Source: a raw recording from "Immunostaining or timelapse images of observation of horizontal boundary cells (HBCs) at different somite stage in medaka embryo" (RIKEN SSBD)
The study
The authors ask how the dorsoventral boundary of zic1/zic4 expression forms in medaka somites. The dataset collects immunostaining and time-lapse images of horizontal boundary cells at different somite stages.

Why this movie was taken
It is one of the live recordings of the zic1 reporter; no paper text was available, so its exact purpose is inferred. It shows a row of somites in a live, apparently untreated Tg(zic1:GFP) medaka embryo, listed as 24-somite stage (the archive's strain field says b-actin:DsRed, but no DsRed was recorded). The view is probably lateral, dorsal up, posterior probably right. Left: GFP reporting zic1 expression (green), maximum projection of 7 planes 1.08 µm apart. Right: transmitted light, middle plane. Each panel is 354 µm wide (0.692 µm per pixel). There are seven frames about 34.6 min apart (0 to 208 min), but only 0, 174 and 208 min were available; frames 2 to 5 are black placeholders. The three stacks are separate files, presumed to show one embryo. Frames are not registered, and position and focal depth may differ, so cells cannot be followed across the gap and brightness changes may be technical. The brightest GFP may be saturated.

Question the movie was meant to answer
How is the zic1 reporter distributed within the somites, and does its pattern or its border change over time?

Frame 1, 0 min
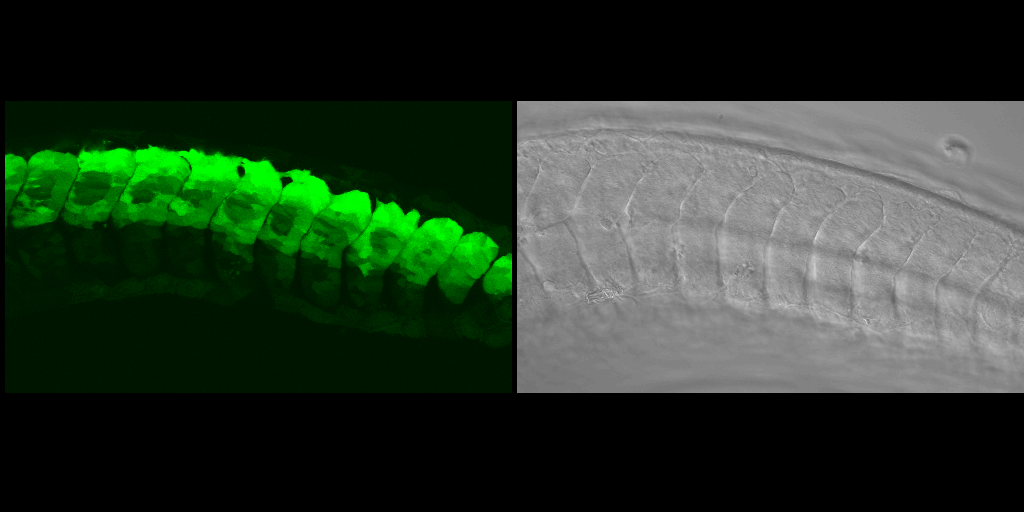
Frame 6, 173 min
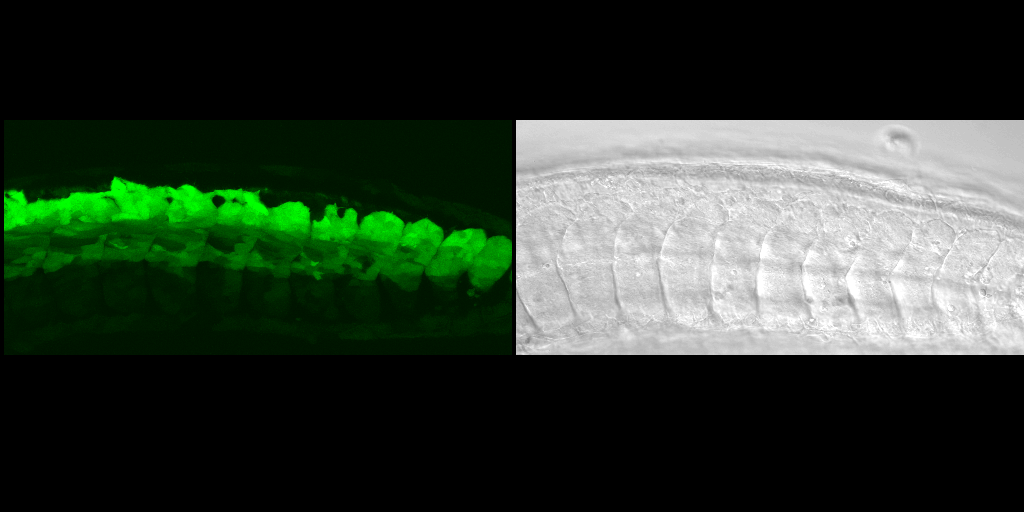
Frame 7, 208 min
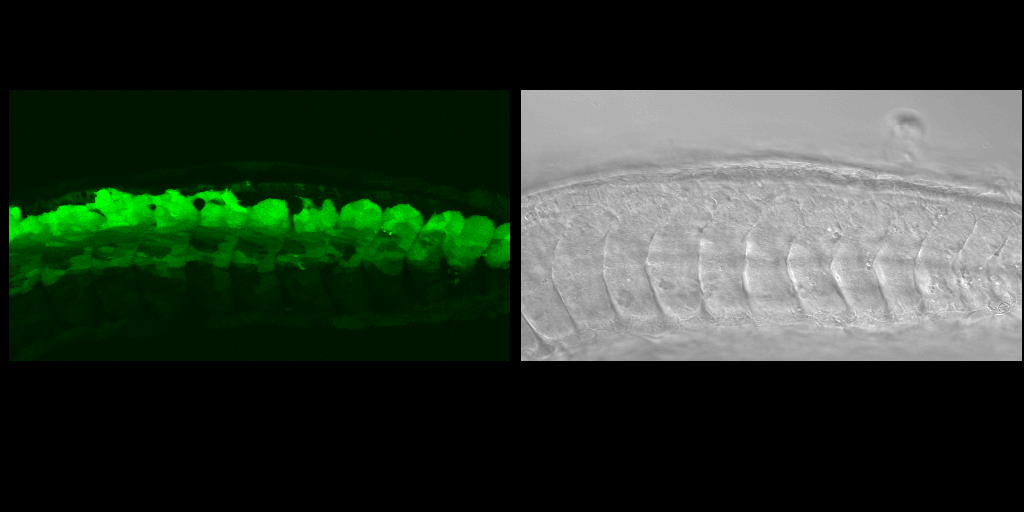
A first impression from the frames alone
A second border inside the zic1 domain becomes straight and continuous across somites while the ventral limit stays ragged. At 0 min the lower edge of the bright cap is irregular and interrupted by bright cells ringing the core. By 173 min, and again at 208 min, it is a nearly straight line running along the body axis through several somites. The ventral limit still steps by about a cell. The border that visibly sharpens is therefore between cap and myotome-like cells, not the dorsoventral limit the movie was meant to follow. This could reflect dermomyotome cells sorting from elongating fibres, or a step in zic1 transcription. A change in the optical slice could also contribute.

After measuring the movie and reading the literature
Bright dorsal cells stand out as neighbours dim
In one medaka embryo, the border below the brightest dorsal cells of eight body segments became more conspicuous over three hours because the block beneath dimmed and took on a fibre-like grain; straightening was not established, and a change in imaging depth could be responsible.

The zic1 reporter marks the dorsal half of each medaka somite at two levels, a bright dorsal cap and a dimmer core above the horizontal myoseptum. The first reader saw the edge between them become straight and continuous by 173 min. Two tests that would settle its nature, looking at single planes through depth and labelling the cell types, cannot be run on this single projected movie.

The straightening itself did not hold up somite by somite: roughness fell in five of eight, not significantly. A joint contour across seven somites becomes more even at two thresholds but hardly at a third. A different tracer found no change in anterior somites, although it hops between edges, and some somites were already straight at 0 min.

What is solid is a change of brightness. The same somites can be recognised by a star-shaped cell and a notched cap. In eight of eight the core loses about half its signal and the cap-to-core ratio rises, from 2.1 to 3.2 and 2.95; axial grain in the core rises in seven and then eight of eight. The bright cells around the core have not vanished: their contrast with it is unchanged. They simply no longer approach the cap's level, so the cap stands out. The ventral limit stays rougher in the joint contour yet remains the steeper edge, so the cap border sharpens in contrast and only slightly in steepness.

The likeliest reading is ordinary layering: dermomyotome above and around myotome, as published for this same line (PMC9075960), with zebrafish Pax7 cells similarly lining the dorsal edge and septa (PMC5667637). Identities here are inferred. Somite age explains part of it: comparing somites three places apart removes the contrast difference, but the core is still dimmer in five of six and seven of seven, and more axially grained in five of six and six of seven. That residue suits a change of frame rather than age.

The projection could therefore have produced much of the result. A 7.6 um slab placed deeper would pass from the surface layer into muscle, and the three stacks are separate and unregistered. The one depth proxy that could be measured, transmitted-light border contrast by height, shows no dorsal fading and does not support the shift, but it is indirect. Clipping does not explain the border's evenness.

Cell sorting and a transcriptional step remain untested. The source paper could not be opened; the record attributes the images to its Figure S1B. What is left as new is a small contrast measurement in one embryo.

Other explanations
1. Optical depth or tilt alone (about 37%): a 7.6 um slab grazing lateral dermomyotome at 0 min and cutting myotome later. For: three separate unregistered stacks; core dims in all eight somites; differences survive age matching; 0-min shape does not predict later shape. Against: my impression that transmitted-light borders fade dorsally is not borne out (relative contrast at 30-60 px 0.46/0.40 -> 0.53/0.49 -> 0.49/0.44); bright-ring contrast is unchanged; some 0-min somites (-6, -1) already have axial grain and high contrast. Not excluded, since the planes were projected before release.
2. Active sorting of cells (about 3%): no tracking or membrane marker, and per-somite straightening is not significant.
3. A zic1 transcription step (about 3%): stable GFP cannot show it.
4. Saturation, gain or bleaching (about 2%) as the main cause: cap is clipped at 0 min and also dims, but imitating clipping leaves roughness unchanged, and the core falls about half against about 20-26% for the cap (clipping makes the cap loss an underestimate).

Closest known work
PMC9075960 (Heilig et al. 2022; passages opened): nearest. Same reporter line and stage (24 somites); dorsal tip cells are dermomyotome, form protrusions from about 22 somites and give non-myotomal lineages; dermomyotome encloses the myotome. Left as possibly new: only a measured cap/core contrast and its rise over three hours, in one embryo and not separated from depth. The passages read do not treat that border. PMC5667637 (zebrafish 2017; passages opened): Pax7 cells at dorsal edge and myosepta around fibres; other species, later stage. PMC6632013 (review; passages opened): external cell layer and fibre formation; no zic1 border. Abe et al. 2019: not available, not opened.

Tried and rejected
Strongest-gradient tracing: no anterior straightening, but hops between edges. Per-somite roughness: not significant. Loss of the bright ring (my earlier reading): rejected, ring contrast unchanged. Fading transmitted-light borders as evidence of depth: rejected by measurement. Dim GFP above the somites as depth gauge: inconclusive. Transmitted-light grain as a fibre measure: does not show the GFP trend. Clipping as the cause of roughness change: rejected. Different embryos: rejected from the shared landmark somite. P values treat somites of one embryo as independent and are uncorrected.

